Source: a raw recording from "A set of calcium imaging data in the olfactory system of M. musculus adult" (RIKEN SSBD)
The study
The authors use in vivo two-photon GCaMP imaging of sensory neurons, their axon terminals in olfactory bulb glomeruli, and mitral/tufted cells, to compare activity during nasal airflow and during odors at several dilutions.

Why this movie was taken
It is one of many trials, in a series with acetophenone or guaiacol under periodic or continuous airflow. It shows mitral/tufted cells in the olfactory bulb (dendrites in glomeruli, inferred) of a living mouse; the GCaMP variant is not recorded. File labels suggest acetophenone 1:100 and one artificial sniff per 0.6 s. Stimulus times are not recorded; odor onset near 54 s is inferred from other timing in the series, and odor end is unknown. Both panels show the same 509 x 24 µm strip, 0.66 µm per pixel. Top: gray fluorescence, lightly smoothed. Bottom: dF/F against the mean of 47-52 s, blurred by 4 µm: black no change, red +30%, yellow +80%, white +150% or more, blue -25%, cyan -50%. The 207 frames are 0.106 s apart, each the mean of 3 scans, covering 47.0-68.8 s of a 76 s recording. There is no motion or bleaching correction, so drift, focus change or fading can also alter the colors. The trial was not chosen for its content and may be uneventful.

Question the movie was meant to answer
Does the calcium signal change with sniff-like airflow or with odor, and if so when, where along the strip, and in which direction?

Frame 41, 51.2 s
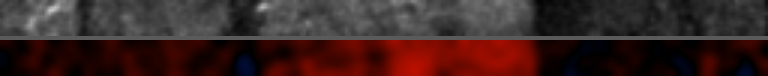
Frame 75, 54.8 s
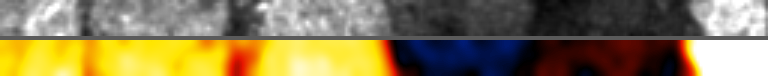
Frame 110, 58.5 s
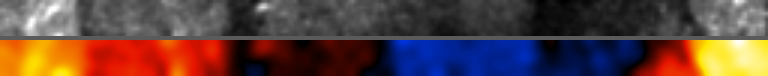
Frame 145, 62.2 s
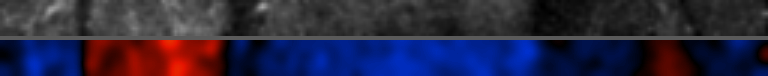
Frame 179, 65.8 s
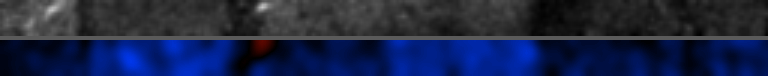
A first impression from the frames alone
Suppression of the airflow-driven glomerulus deepens while most odor excitation is weakening. Seen: the domain first gives two full but late odor peaks (55.0 and 55.6 s), then sinks. It is darkest in the sampled frames at about 59.4-60.7 s, when far-end pulses have already shrunk and the neighbour's excitation is over; it is released from about 60.4-61.5 s. Known: odor suppression of mitral/tufted cells is common. Inference: inhibition proportional to instantaneous total excitation should be strongest at about 55 s, so a slowly integrating process fits better. Candidates are accumulating interneuron inhibition, gradual loss of sensory drive, or inhibition from a source outside the strip. The delay appearing before the amplitude loss suggests two separate steps.

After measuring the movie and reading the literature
Odor suppression grows over three seconds, then plateaus
In a mouse smelling acetophenone, one patch of olfactory-bulb output cells that pulses with each puff of air gives two late, large peaks and then sinks to a low plateau, in 2 of 2 matching trials; a quick suppression plus a fading odor excitation can explain this about as well as slowly building inhibition.

The cause could not be tested: no movie of sensory terminals, glutamate or blocked inhibition was available, and valve times are not recorded. What follows is one domain in one field of view, with two trials of the main condition.

The olfactory bulb responds to moving air as well as to odor. One domain of this strip, probably a glomerulus filled with mitral/tufted dendrites, brightens with every 0.6 s artificial sniff before odor, without decline. The question is why acetophenone silences it progressively while other domains lose their own excitation.

The observation holds in 2 of 2 trials. The first two odor peaks are about 115-180 ms late and larger than airflow peaks. The sniff average then drops from about +0.1 to -0.45 and the rhythm halves. Three details change. The fall is nearly complete by about 58 s and then flat. Recovery is partial, with the mean still -0.18 at 68 s. Two other domains stay excited throughout. Motion, fading, saturation and frame averaging do not account for it.

The inference is weaker. Inhibition that simply follows total excitation is excluded, but a slow integrator is not the only alternative. In 2 of 2 trials with continuous airflow, where this domain has no rhythm, acetophenone first makes it dip by about 40% and then peak. Some suppression is therefore there from the first sniff, and later peaks shrink faster than troughs deepen. Quick suppression plus an adapting odor excitation explains the early peaks and the fall. It predicts the twin trial almost as well as a four-second integrator plus the same excitation (RMSE 0.078 and 0.068).

Several measurements count against a firm choice. The dip begins within a frame of the first excitation elsewhere, so a loss of tonic drive is possible. Troughs after the first do deepen. The match between this domain and total excitation is no better than a match with any smooth decay. A slow component is needed for the long recovery, and it is not special to this domain: its dim, hardly rhythmic neighbour sinks too. The larger loss under periodic airflow (20 against 6.6 units) suits removal of airflow-driven input.

Published imaging found suppressed output usually paired with suppressed glutamate in awake mice (PMC8059884). Left as new is only the order of events: delay first, loss later, with about half to 60% of the delay gone at the first post-odor peak. The probable source paper concerns odor-dependent phase; its text was not available, so priority is unresolved.

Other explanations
1. Slowly accumulating (leaky) inhibition: about 25%. For: pure instantaneous proportional inhibition fails (RMSE 0.305 against data SD 0.21); leaky tau 4 s plus D7-like excitation gives the lowest odor-window error (0.068); over odor plus post-odor the best model has constant and slow suppression plus excitation (0.057); troughs after the first deepen in 4 of 4 acetophenone trials; slow recovery. Against: the first-sniff dip in 2 of 2 continuous trials; onset tau 0.9-1.5 s and recovery of 10 s or more do not fit one time constant; leaky inhibition alone is worse (0.126 at best).
2. Loss of sensory drive (adaptation, antagonism, or odor inhibiting the airflow-driven sensory neurons), or a change of airflow with the odor valve: about 25%. For: the fall is about 20 units with periodic and 6.6 with continuous airflow, as if the airflow-driven part were removed; the dip starts with, not measurably after, other domains' excitation; PMC8059884 finds suppressed calcium usually paired with suppressed glutamate in awake mice. Against: guaiacol under the same continuous protocol gives only a -.23 dip, later, so a valve artefact alone is unlikely. Sensory terminals not testable here.
3. Bulb-wide slow depression or neuropil shading: contributes. D5 has almost no airflow rhythm yet falls to about -.3 with tau 1-2 s.
4. Motion, focus or bleaching: under 3%. 5. Indicator decay: under 3%, because the 0.6 s rhythm is resolved.

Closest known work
NEAREST OPENED: PMC8059884: glutamate and calcium in M/T tufts; facilitating, adapting and suppressive changes over successive inhalations; suppressed calcium usually matched by suppressed glutamate in awake mice. Same: slow change over sniffs and suppression. Left as new: in one domain, an airflow rhythm whose peaks are delayed before mean and amplitude fall, with different recovery; I did not see this in the passages read.
PMC12236928 (opened): short window of excitability, then prolonged odor-evoked inhibition; M/T cells of later-activated glomeruli are suppressed. Differs: within a sniff, not over ten.
PMC6597857 (opened): inhalation-linked suppression in M/T cells, also to clean air; detection depends on baseline activity, which fits the larger loss under periodic airflow.
PMC13116878 (opened): basal, partly airflow-driven glomerular activity; no odor-induced decline in the passages read.
PMC7335155 (abstract only): antagonism in sensory neurons. PMC4585128 (abstract only): habituation reflecting reduced peripheral input over a 30 s odor. PMC6367436 (abstract only): lateral inhibition is selective.

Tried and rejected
Inhibition proportional to instantaneous total excitation, alone: rejected (RMSE 0.305). Leaky inhibition without excitation: inferior in the periodic trials (0.126 at best), but not in the continuous ones. Constant inhibition plus D3's transient: too brief (0.129). Positive tracking of total excitation as evidence of common adaptation: withdrawn, a generic decay does as well. Dip measurably later than D7's rise: withdrawn, only its minimum is later. Return of most of the delay at odor end: narrowed to half to 60%. Decline confined to the airflow-driven domain: rejected, D5 follows. Early peaks as scatter from D3: unlikely, the increase is flat across D4 (+.35 to +.50). Motion: no relevant shift. Fit caution: about ten sniffs per trial, smooth traces, several time constants tried; several fits sat at the zero bound or longest tau.

